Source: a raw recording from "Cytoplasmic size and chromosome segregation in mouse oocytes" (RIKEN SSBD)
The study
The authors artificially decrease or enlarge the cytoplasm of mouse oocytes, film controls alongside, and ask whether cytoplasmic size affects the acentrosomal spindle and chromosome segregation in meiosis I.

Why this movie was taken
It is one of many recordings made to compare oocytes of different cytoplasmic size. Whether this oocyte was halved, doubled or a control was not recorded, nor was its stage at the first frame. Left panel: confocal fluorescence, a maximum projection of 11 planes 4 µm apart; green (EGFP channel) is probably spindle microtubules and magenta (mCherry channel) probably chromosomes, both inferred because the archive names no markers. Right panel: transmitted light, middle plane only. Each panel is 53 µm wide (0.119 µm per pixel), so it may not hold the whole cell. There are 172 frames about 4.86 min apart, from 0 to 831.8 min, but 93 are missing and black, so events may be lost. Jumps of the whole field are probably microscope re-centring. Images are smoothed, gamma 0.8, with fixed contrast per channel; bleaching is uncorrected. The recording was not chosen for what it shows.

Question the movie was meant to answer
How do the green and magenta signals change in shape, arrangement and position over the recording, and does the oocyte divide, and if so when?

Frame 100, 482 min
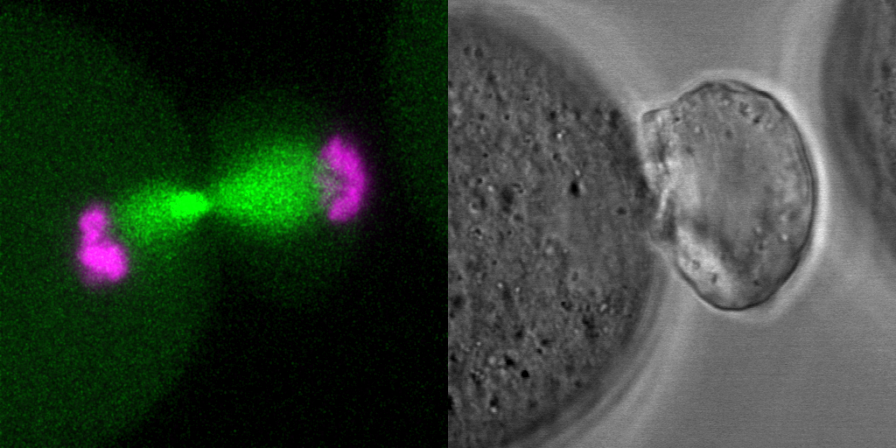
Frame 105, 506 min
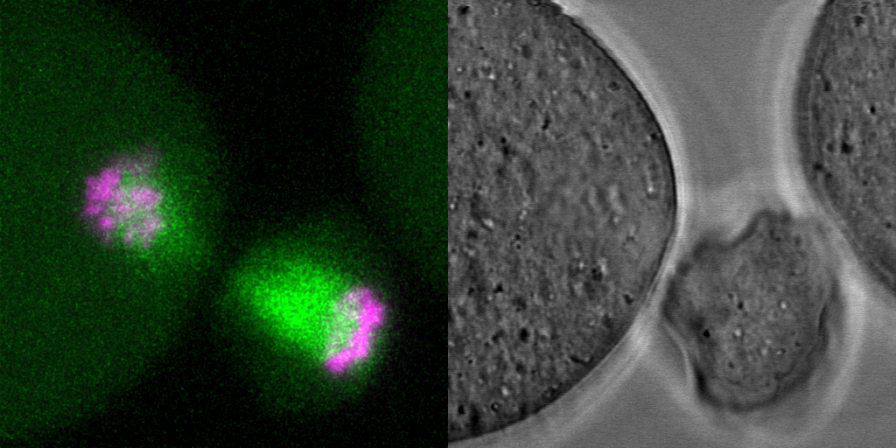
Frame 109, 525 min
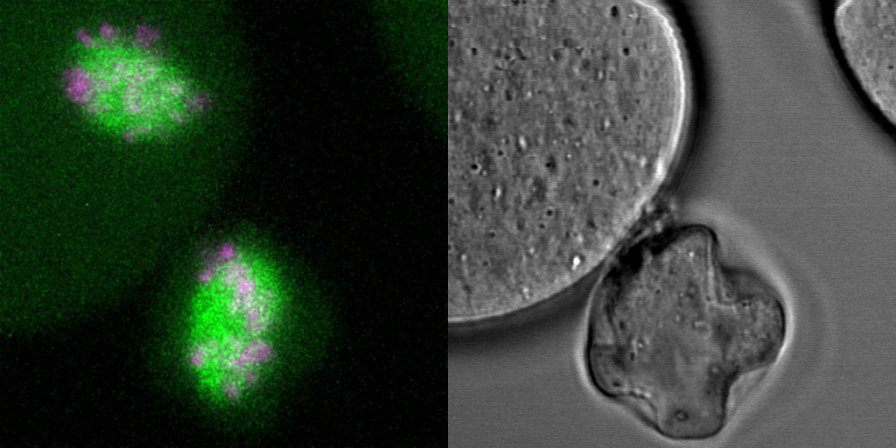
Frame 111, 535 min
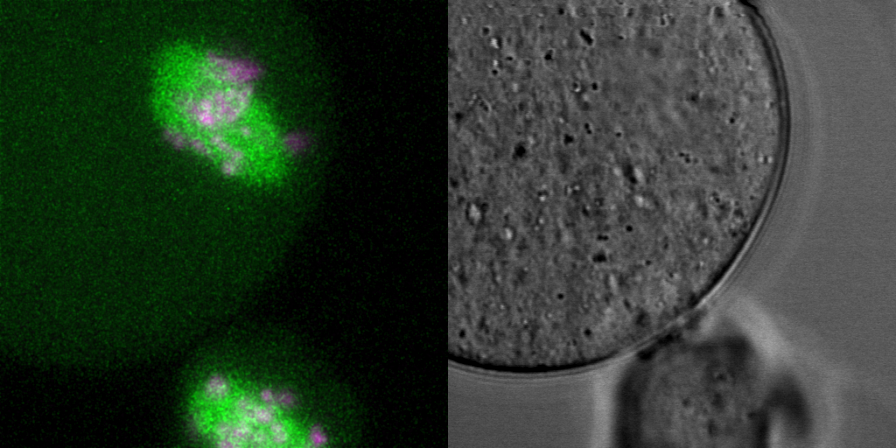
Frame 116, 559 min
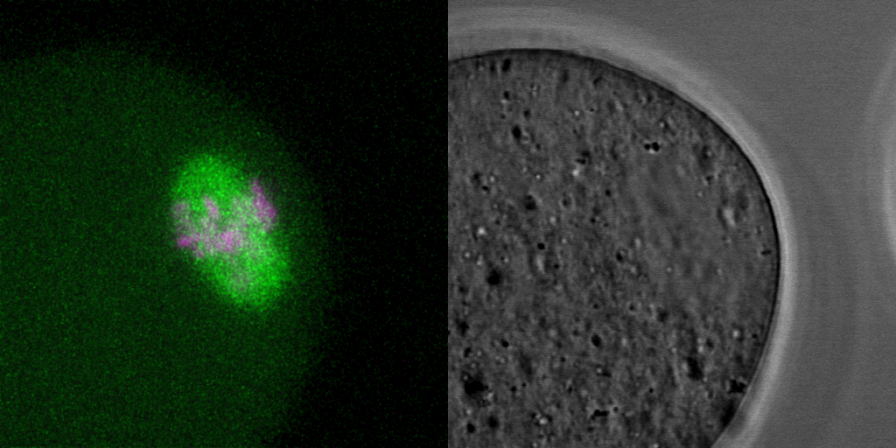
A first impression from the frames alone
The large polar body loosens its chromosome plate and rebuilds a dense microtubule array almost in step with the oocyte. Seen: at 482-506 min the polar body holds a tight curved chromosome plate on the old half-spindle. By 520-525 min its chromosomes are dispersed over a new elongated array, while the oocyte does the same. The array is still there at 535-545 min, when the cell leaves view. Known: many first polar bodies degrade or stay inactive, although second divisions of polar bodies do occur. Inference: a cell about 20 by 27 µm may inherit enough Cdk1-cyclin, tubulin and pole material to run its own meiosis II assembly, with a delay of only minutes. The near-synchrony could come from inherited cell-cycle state or from a bridge that is still open. A similar case was noted in another oocyte of the set, so it may depend on polar-body size.

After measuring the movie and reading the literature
Large polar body forms a spindle-like array
Just after one mouse egg cell's first division, its small discarded sister loosened its chromosomes into a spindle-like array of microtubules about seven minutes after the egg did; of two other such sister cells seen, one did so later and in a disordered form, and one was not seen to do it before it left view.

Tests that could not be run or came out against the claim come first. There is no z-stack, Cdk1 sensor or bridge cut, so cause is untested. Near-synchrony holds in 1 of 3 polar bodies, array formation in 2 of 3, and size does not separate them. In the main polar body integrated microtubule signal is flat while the chromosomes disperse, so new polymerisation is not proved.

After meiosis I a mouse oocyte goes straight on to build a second spindle. The polar body beside it is usually thought of as discarded. In this recording both cells hold a compact chromosome plate at the end of the old half-spindle until 496 min. The oocyte's chromosomes then spread over its microtubules at about 504 min and the polar body's at about 511 min, 6-8 min apart by two measures. By 530 min the polar body holds a discrete array, 21 x 9 µm at half maximum, roughly ten times brighter than the surrounding cytoplasm and with chromosomes along its length. Both cells share consecutive frames, so splicing or bleaching is an unlikely source. A maximum projection can, however, change apparent length and total signal when a body tilts: part of the elongation and intensity change may be tilt, although tilt alone does not place chromosomes along a lengthened array.

The other movies narrow the claim. In 2014_3_19_L30 the polar body's half-spindle first becomes diffuse, then bundles reappear by about 688 min and fill much of the cell. Its chromosomes spread about 39 min after the oocyte's and are unaligned in every later frame viewed, to 995 min. In 2013_12_19_L16 a polar body nearly as large loses its half-spindle, keeps a compact chromosome sheet of 31-39 µm2 from 770 to 791 min, and shows no gain of microtubule signal before it leaves view. The fourth movie shows no division in the frames viewed.

A persisting M-phase state inherited at division is the simplest explanation, but it is inference. An open bridge remains possible: microtubules in it are visible to 496 min and faint or lost at 501 min, which does not show that cytoplasm is closed.

The source abstract does not mention the behaviour; its full text was not reachable. The nearest paper opened shows that enlarged meiosis I sister cells can complete meiosis II (PMC4074394). What remains is a timed comparison of sister cells, from three pairs that all behave differently: real, modest, and a case of a known capacity.

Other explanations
1. Remodelling of inherited half-spindle polymer without new polymerisation (about 30% in the main PB): for, integrated green is flat at 506-520 min and its largest rise precedes dispersal; against, array length doubles and green rises again at 525-530 min. Turnover or photobleaching would be needed to decide; not possible here. 2. Pure face-on turning of the old half-spindle (about 5%): the PB rolls, but turning alone does not give a 21 µm array with chromosomes along it. No z-stack, so not formally closed. 3. Synchrony through an open bridge (about 30%) versus shared inherited state (about 60%): the green bridge is visible to 496 min and faint or lost at 501 min; microtubule loss does not show closure. Undecided. 4. Early degeneration as the sole cause (about 10%): the PB is lobed; in 2014_3_19_L30 clumps coarsen after about 970 min. 5. Splice, bleaching or contrast artefact (under 2%): consecutive frames hold both cells, bleaching would reduce green.

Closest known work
Nearest opened: PMC4074394: DMSO-treated mouse oocytes with large polar bodies or two near-equal cells; after sperm injection into both cells of the latter, each extrudes a second polar body. Same: an enlarged meiosis I sister can carry out meiosis II. Differs: drug-induced, fixed images, no timing. PMC7253481 (passages): live EGFP-Map4/H2B-mCherry imaging, rapid MII spindle re-formation in the oocyte; no PB spindle in passages read. PMC10654508 (passages): midbody cap keeps nascent translation on the egg side; calls the PB non-functional. PMC3256179, PMC3072972 (passages): symmetric meiosis I. PMC3179692, PMC8962687 (passages): PBs destined to degenerate; large PBs. PMC4418673 (abstract only): MII entry without interphase. From memory, untested: metaphase-like chromosomes of mouse PB1, its use in nuclear transfer, dividing PB1 in Mos-null oocytes. Left as new: only the timed comparison of the two sister cells, not found in ten searches.

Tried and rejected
Withdrawn after a check: that a falling offset in the other movies marks array formation. In 2014_3_19_L30 the offset collapses because the half-spindle becomes diffuse (it falls 5-7 min before the oocyte's), and in 2013_12_19_L16 because it dissolves; the offset measure is valid only where a discrete array is seen. Withdrawn: 2013_12_19_L16 as a partial repeat, and green gain in the main PB as proof of new polymer. Rejected as unsupported: size dependence (3 PBs); general near-synchrony (1 of 3). Dropped: green levels compared across movies (contrast set per movie); main PB after 530 min (edge); late automated areas in 2014_3_19_L30 (objects split), judged by eye. No lag was computed in 2013_12_19_L16 (plate faint before 770 min). Two intended searches were refused. Not run for lack of data: z-stack, Cdk1 sensor, bridge cutting, photobleaching.

